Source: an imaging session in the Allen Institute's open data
# An hour of 8 Hz flicker in mouse visual cortex: a steady rhythm and a lasting after-response

Ten minutes into this recording, a light began to flash eight times a second. The mouse, running at nearly 60 cm/s, came to a halt within about two seconds. It soon ran on, and the light kept flashing for an hour.

Its primary visual cortex never tired of the stimulus. Nearly half of the neurons followed the flashes, each at its own moment in the cycle, and the rhythm was as strong near the end as at the start. Yet the population's average calcium barely changed. Activity shifted towards a minority of cells, most of them about 200 to 250 µm deep. When the light stopped, the rhythm vanished at once, and a small, mostly deeper group of neurons switched on and stayed on for minutes.

## The circuit and the experiment

Primary visual cortex (V1) receives signals from the retina through the thalamus, mainly in layer 4, which passes them up to layers 2 and 3. Separate retinal pathways signal brightening (ON) and darkening (OFF). Flicker tests how well this chain preserves timing. Electrical recordings in mice show that locking to fast flicker, especially at 40 Hz, weakens from thalamus to layer 4, and again from layer 4 to layer 2/3 (Schneider and colleagues, Cell Reports, 2023). Prolonged flicker is also being explored as a therapy, so it matters what an hour of it does to individual cells.

The mouse was a female, about eight and a half months old, head-fixed on a disc with no task. She ran more than 90% of the time, averaging 35 cm/s before, during and after the flicker. Her neurons, excitatory and inhibitory alike, expressed the fast calcium indicator jGCaMP8s, tethered to ribosomes to confine it to cell bodies. Two-photon imaging followed 1,966 neurons in seven planes from 89 to 318 µm deep, in a column 400 µm wide. These depths probably span layer 2/3 and approach layer 4.

The session is labelled "8hz", but its stimulus log lists only films. The flicker is known from a trace of its light that reached the microscope's detector: on for 62.5 ms, off for 62.5 ms, for 60 minutes, with 10 minutes of recording before and about six and a half after. Its source and brightness are unknown. The stray light was subtracted from the neurons' signals. Each neuron was sampled only 9.5 times a second, but the samples fell at ever-changing points in roughly 28,800 cycles, which reveals its average cycle in fine detail.

The logged films left no detectable mark. An 81-second film was repeated 20 times during the flicker, and the median neuron's correlation between repeats was zero. The whole population identified the current second of the film 1.2% of the time, exactly chance. Flicker might have swamped the film, but the neurons also ignored the 19 changes of clip that came without flicker. My guess is that the screen was hidden from the mouse. If so, the periods before and after show the cortex with little visual drive.

## Nearly half the neurons follow the flashes

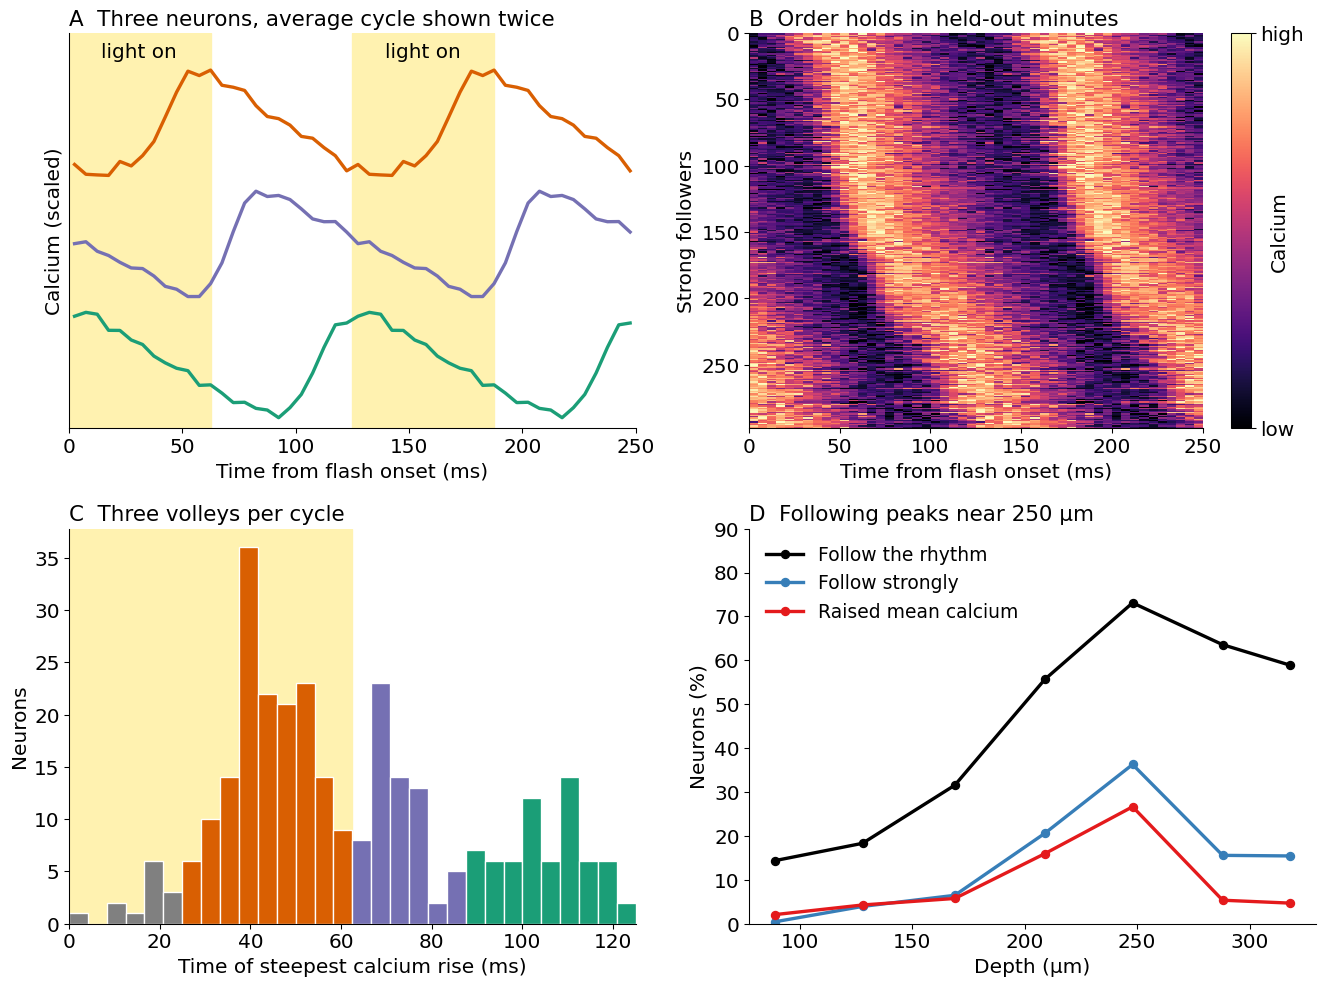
The calcium of 898 neurons, 46% of the total, rose and fell with the flicker. I call these followers. The same test found no followers before the light came on. In an eighth, shallower plane with no visible cells, which received the same stray light, only one of 227 patches passed. A subset of 298 strong followers had an 8 Hz component more than 50 times the power of their background noise. The response was very unequal, with 50 neurons carrying half of all the rhythmic power.

These signals have the shape expected of spiking. The stray light was a square wave, whereas strong followers typically traced a sawtooth (panel A), climbing from trough to peak in a median of 42 ms and sinking for the rest of the cycle. The ripple is small, however. It accounted for 0.2% of the noisy signal's variance in the median follower and 7% in the best. Most followers probably have a preferred moment to fire without firing on every flash.

Depth mattered greatly (panel D). Followers made up 14% of neurons at 89 µm, 32% at 169 µm, 73% at 248 µm and 59% at 318 µm. The three upper planes were imaged with a separate beam and gave weaker signals, but that explains only part of this. Among the neurons with the clearest activity before the flicker, 36–47% followed in the three upper planes and 64–80% in the four lower ones. Among the neurons most active during the flicker, the gap nearly closed, to 75–83% against 85–96%. Superficial neurons can therefore keep time, but the flicker seems to activate few of them. That resembles the weakening above the input layer known for faster flicker. The dip below 248 µm may partly reflect blurrier imaging at depth.

## Each cycle contains three volleys

A neuron's calcium rises most steeply at about the time it fires. Among strong followers this moment was a dependable property of the cell, differing by a median of 2.5 ms between alternate minutes of the hour. The neurons thus formed a repeatable sequence (panel B), with three overlapping clusters (panel C).

The first volley held 52% of strong followers and came about 45 ms after the light turned on. The second held 22% and was tightly grouped around 71 ms. The third, also 22%, came around 105 ms, which is about 43 ms after the light turned off. Neurons with different timing were intermingled, and close neighbours were hardly more alike than cells hundreds of micrometres apart.

The matching delays of the first and third volleys suggest that they are the ON and OFF responses. Within the first volley, deeper neurons led. Those at 288–318 µm rose at a median of 39 ms and those at 209 µm or shallower at 47 ms, as expected if excitation climbs from layer 4.

The middle volley is the surprise. It comes only about 8 ms after the light goes off, too soon to be a response to that darkening. It is also local: 59 of its 65 neurons lay at 209 or 248 µm, compared with two-thirds of all strong followers, and only five lay deeper. It could be a second round of excitation within layer 2/3, released as the inhibition recruited by the first volley wears off. It could also reflect a slower input pathway. A periodic stimulus cannot decide this, and any of these delays could in principle be a whole cycle longer.

## Flicker redistributes activity

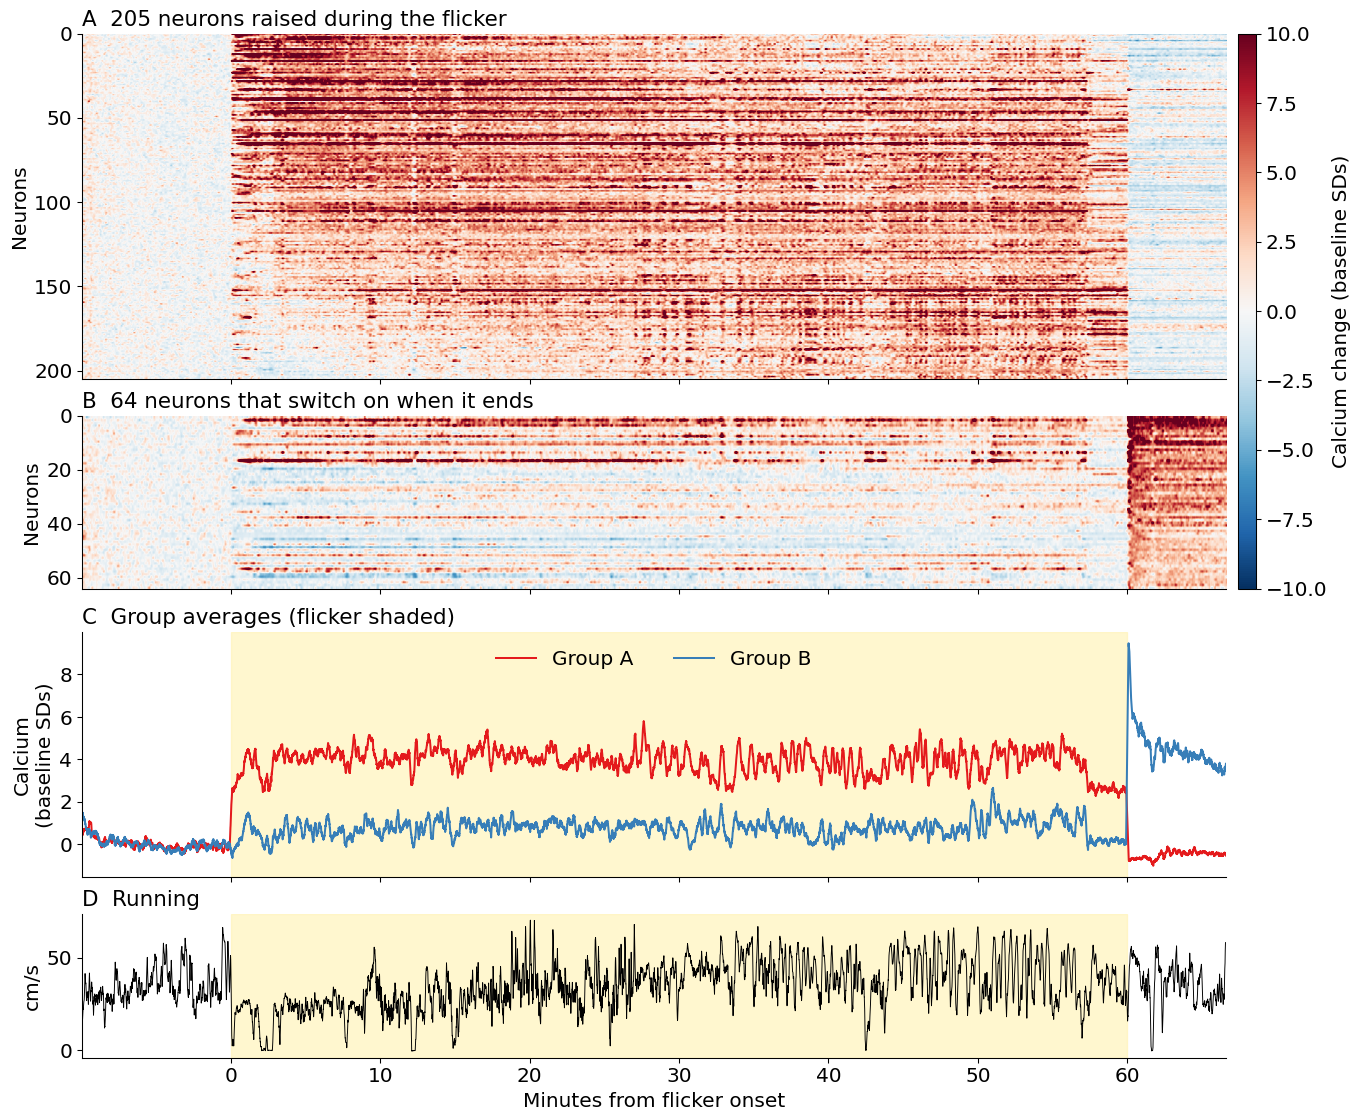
Averaged over all neurons, the calcium signal during the flicker was within 1% of its earlier level. Large transients, which probably mark bursts of spikes, occurred at 0.60 per neuron per minute before the flicker, 0.58 during it and 0.55 afterwards. These counts are rough, because stray light adds noise and steady firing hides transients. Beneath the flat total, the rate rose from 0.68 to 0.91 at 209–248 µm. It fell from 0.55 to 0.37 in the planes above and from 0.56 to 0.44 in those below, although the deep planes recovered over the hour. The busiest 5% of neurons produced 29% of the transients before the flicker, 41% during it and about half afterwards.

Mean calcium picked out the same band. In 205 neurons, 10% of the population, it stood clearly higher during the flicker than both before and after (group A in the figure). Of these cells, 93% were followers. They made up 27% of neurons at 248 µm but only about 5% in the two deepest planes, even though most neurons in those planes followed the rhythm. Keeping time with a stimulus and being made more active by it are therefore different things. Only 49 neurons were lowered, most of them marginally, although calcium imaging sees suppression poorly in cells that are already quiet.

One possible mechanism is broad inhibition that grows with excitation, so that strongly driven cells gain while the rest are held down. Inhibitory cells could not be identified here, so this is an interpretation. One observation counts against it: the upper planes did not recover when the flicker ended, and their decline may be ordinary settling over the session.

## The rhythm holds, and its third volley grows

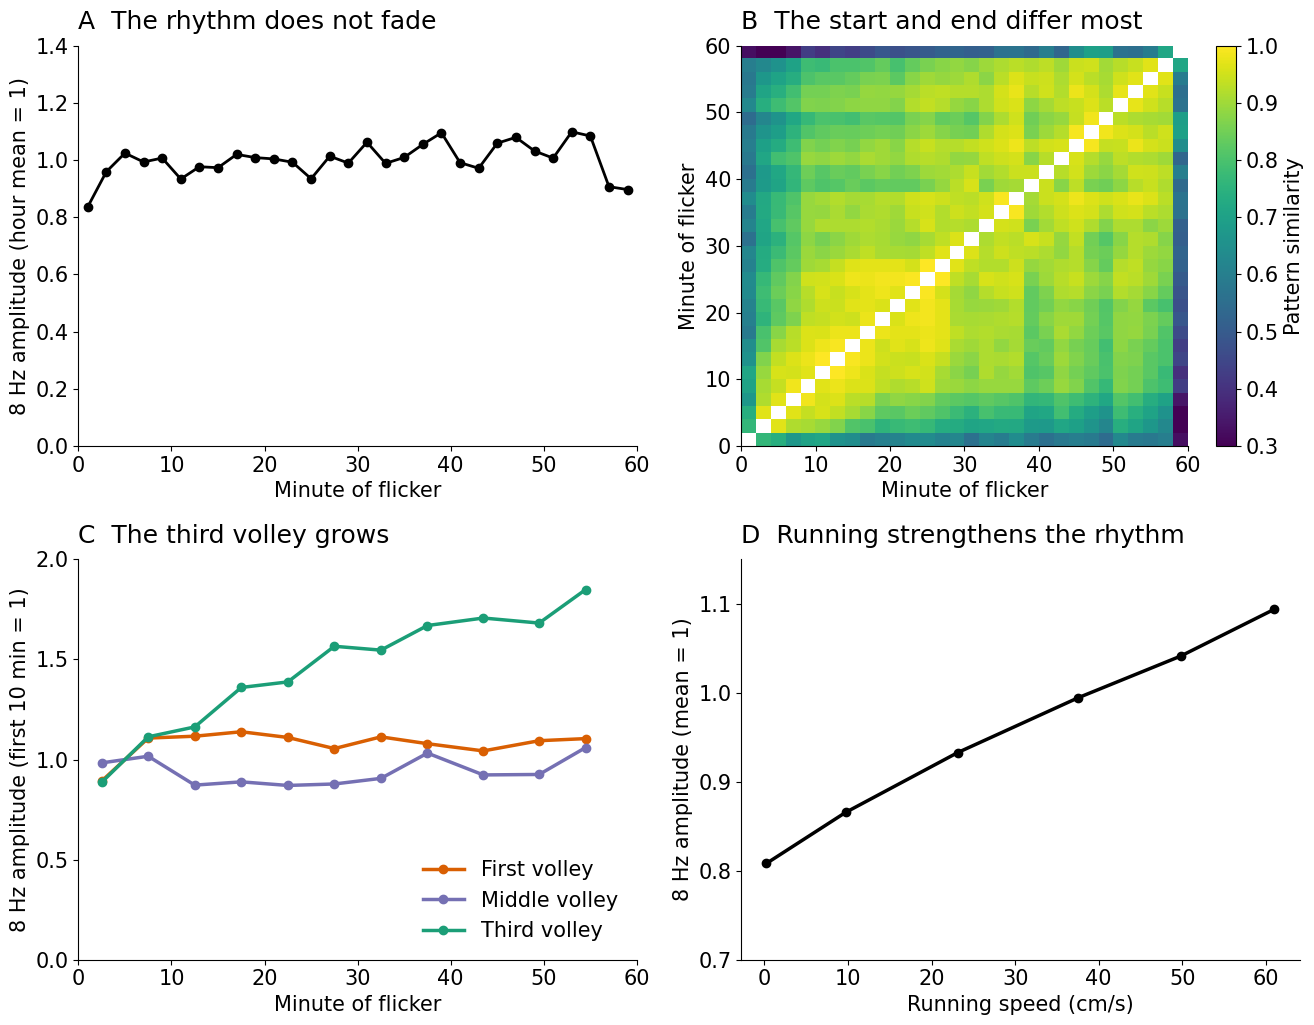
Sensory responses commonly shrink with repetition. Here the population's 8 Hz amplitude was 0.96 of its hourly mean in the first ten minutes and 1.06 in minutes 47–57 (panel A). The mouse ran faster later on, but even at matched speeds the late response was slightly larger. Its timing slipped by only about 3 ms. Adaptation within the first few flashes would have been missed.

For most of the hour, largely the same neurons carried the rhythm. On a scale where 1 means the same cells responding with the same relative strength and timing, allowing for noise, the population pattern scored 0.96 across two minutes, 0.85 across twenty and 0.66 across fifty (panel B). Much of that fall came from the two ends of the hour. The first two minutes scored only 0.76 against the next two, whereas minutes 10–20 still scored 0.88 against minutes 47–57.

The clearest slow change was in the third volley, the presumed OFF response (panel C). It grew 1.8-fold between the first ten minutes and minutes 47–57, or 1.6-fold at matched running speeds, while the other two volleys changed by about 10% or less. Over that span, 22% of strong followers more than doubled their amplitude, nearly half of them in the third volley, and 5% fell below half. Between interleaved minutes, about 1% did either. The imaged planes ended within 1.5 µm of where they began, so drifting focus is an unlikely cause.

The last change was abrupt. At minute 57, around a spell of slow, irregular movement, many driven neurons fell quiet and others strengthened. Similarity across this event was 0.61, against 0.90 or more for comparable intervals after the opening minutes. The stray light changed by only 2%, and running speed was much the same on either side.

The slow growth could come from ON and OFF pathways adapting differently, perhaps already in the retina. The sudden switch suggests something simpler, such as a shift in eyelid or gaze, perhaps after grooming, that altered the light reaching the retina. No eye measurements were available, and the same explanation could apply to the slow change. Neither should be taken as evidence of learning.

## Running strengthens the rhythm without shifting it

The rhythm grew steadily with speed, from 0.81 of its mean amplitude when the mouse stood still to 1.09 at about 60 cm/s (panel D). In all eleven five-minute stretches examined, it was larger during the fastest quarter of the time than during the slowest, by 17% on average. Timing differed by about half a millisecond, which was not distinguishable from zero.

Running was more than a uniform amplifier. During the flicker, 28% of neurons became more active with speed and 14% less active. Which neurons did so depended on the light. The pattern of speed preferences across cells correlated at 0.53 between the two halves of the baseline, and at 0.54–0.64 between five-minute stretches of flicker. Between baseline and flicker it correlated at only 0.08–0.16. Afterwards it returned partway towards its original form, correlating with the baseline at about 0.3.

Movement of the brain should affect the same cells with or without flicker, so it is a poor explanation for this change. Other work has shown that the effect of running on V1 cell types differs between darkness and visual stimulation (Pakan and colleagues, eLife, 2016). Probably running, or the arousal that accompanies it, acts on whichever inputs are driving a cell at the time. A wider pupil, admitting more of each flash, could also contribute.

## The rhythm stops at once, but an after-response lasts minutes

An hour of driving left no detectable echo. Between 0.2 and 1.2 seconds after the last flash, the rhythm measured −2% of its preceding strength, with a noise level of 13%. The neurons seem to have been responding flash by flash, although a weak echo, or one lasting a cycle or two, would have been missed.

The cortex did not return to its starting state, however. As the driven neurons dropped to slightly below baseline, 64 others, 3% of the population, stepped up well above both their baseline and their level in the last minute of flicker (group B in the whole-session figure). Arbitrary moments in the periods without flicker produced almost no such steps. Most of these neurons lay deep: 39 of the 64 were at 288–318 µm, planes that held only 22% of the neurons. About a fifth had also been raised earlier in the flicker, and two-thirds had followed its rhythm. Roughly nine in ten of those followers rose while the light was on, and almost none in the third volley, which held about 40% of other deep followers.

Their activity peaked within seconds and then declined slowly. Their large transients averaged 3.2 per minute after the flicker, against 0.44 before it. In the last minute of recording, about six minutes on, 36 of the 64 were still clearly elevated, compared with 2.5% of other neurons. The mouse was running at her usual average speed.

Because these neurons sit nearest the input layer and had mostly fired with the presumed ON response, my guess is that they inherit a lasting signal from a retina readjusting after an hour of flashing light, something like an afterimage. Release from cortical inhibition is another possibility. The flicker ended only once, so this is a single observation. Its full duration is unknown, and the end of a steady light might have done the same.

## A few dozen neurons tell the time, partly along existing lines

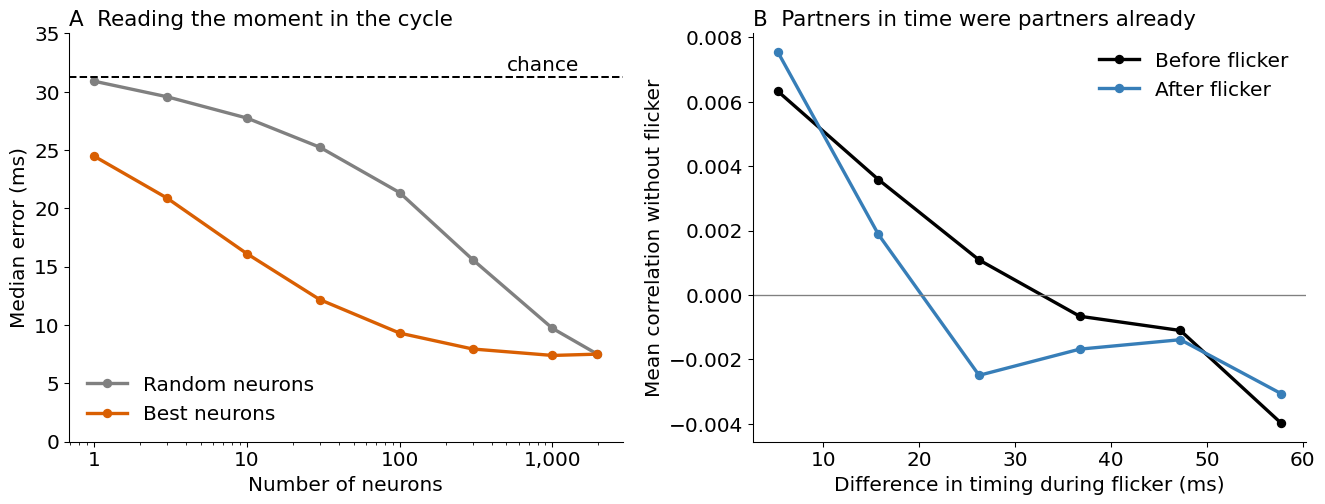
A single imaging sweep through the population revealed where the light was in its 125 ms cycle with a median error of 7.5 ms, on data held out from fitting. Guessing gives 31 ms, as did the plane without cells. The best 10 neurons gave 16 ms, the best 30 gave 12 ms and the best 100 gave 9 ms (panel A). Randomly chosen neurons were far less useful, and it took about 300 to match the best 10. The staggered volleys probably help, since some cells are rising at almost every moment. Running speed was also widely available: 100 random neurons tracked its fluctuations with a correlation of 0.70, and the whole population reached 0.89. All these figures are limited by imaging noise.

The sequence had a faint precursor. Strong followers that would later fire within 10 ms of each other were already more correlated before the first flash than those that would fire more than 40 ms apart (panel B). With running and population-wide fluctuations discounted, and close neighbours excluded, the mean correlations were +0.006 and −0.002. The difference is tiny, but it exceeded all 1,000 shuffles of timing among neurons at the same depth.

After an hour of being driven together, the same pairs scored +0.008 and −0.002, almost unchanged. Some 28,800 shared cycles did not obviously bind them more tightly, though a modest change would have gone unseen. Neurons with similar responses are known to be preferentially connected in mouse visual cortex (Ding and colleagues, Nature, 2025), and shared ON or OFF input would have the same effect. In this one mouse, the flicker appears to have sorted neurons partly along lines that already existed. Its clearest lasting effect was on which cells were active once the light went out.

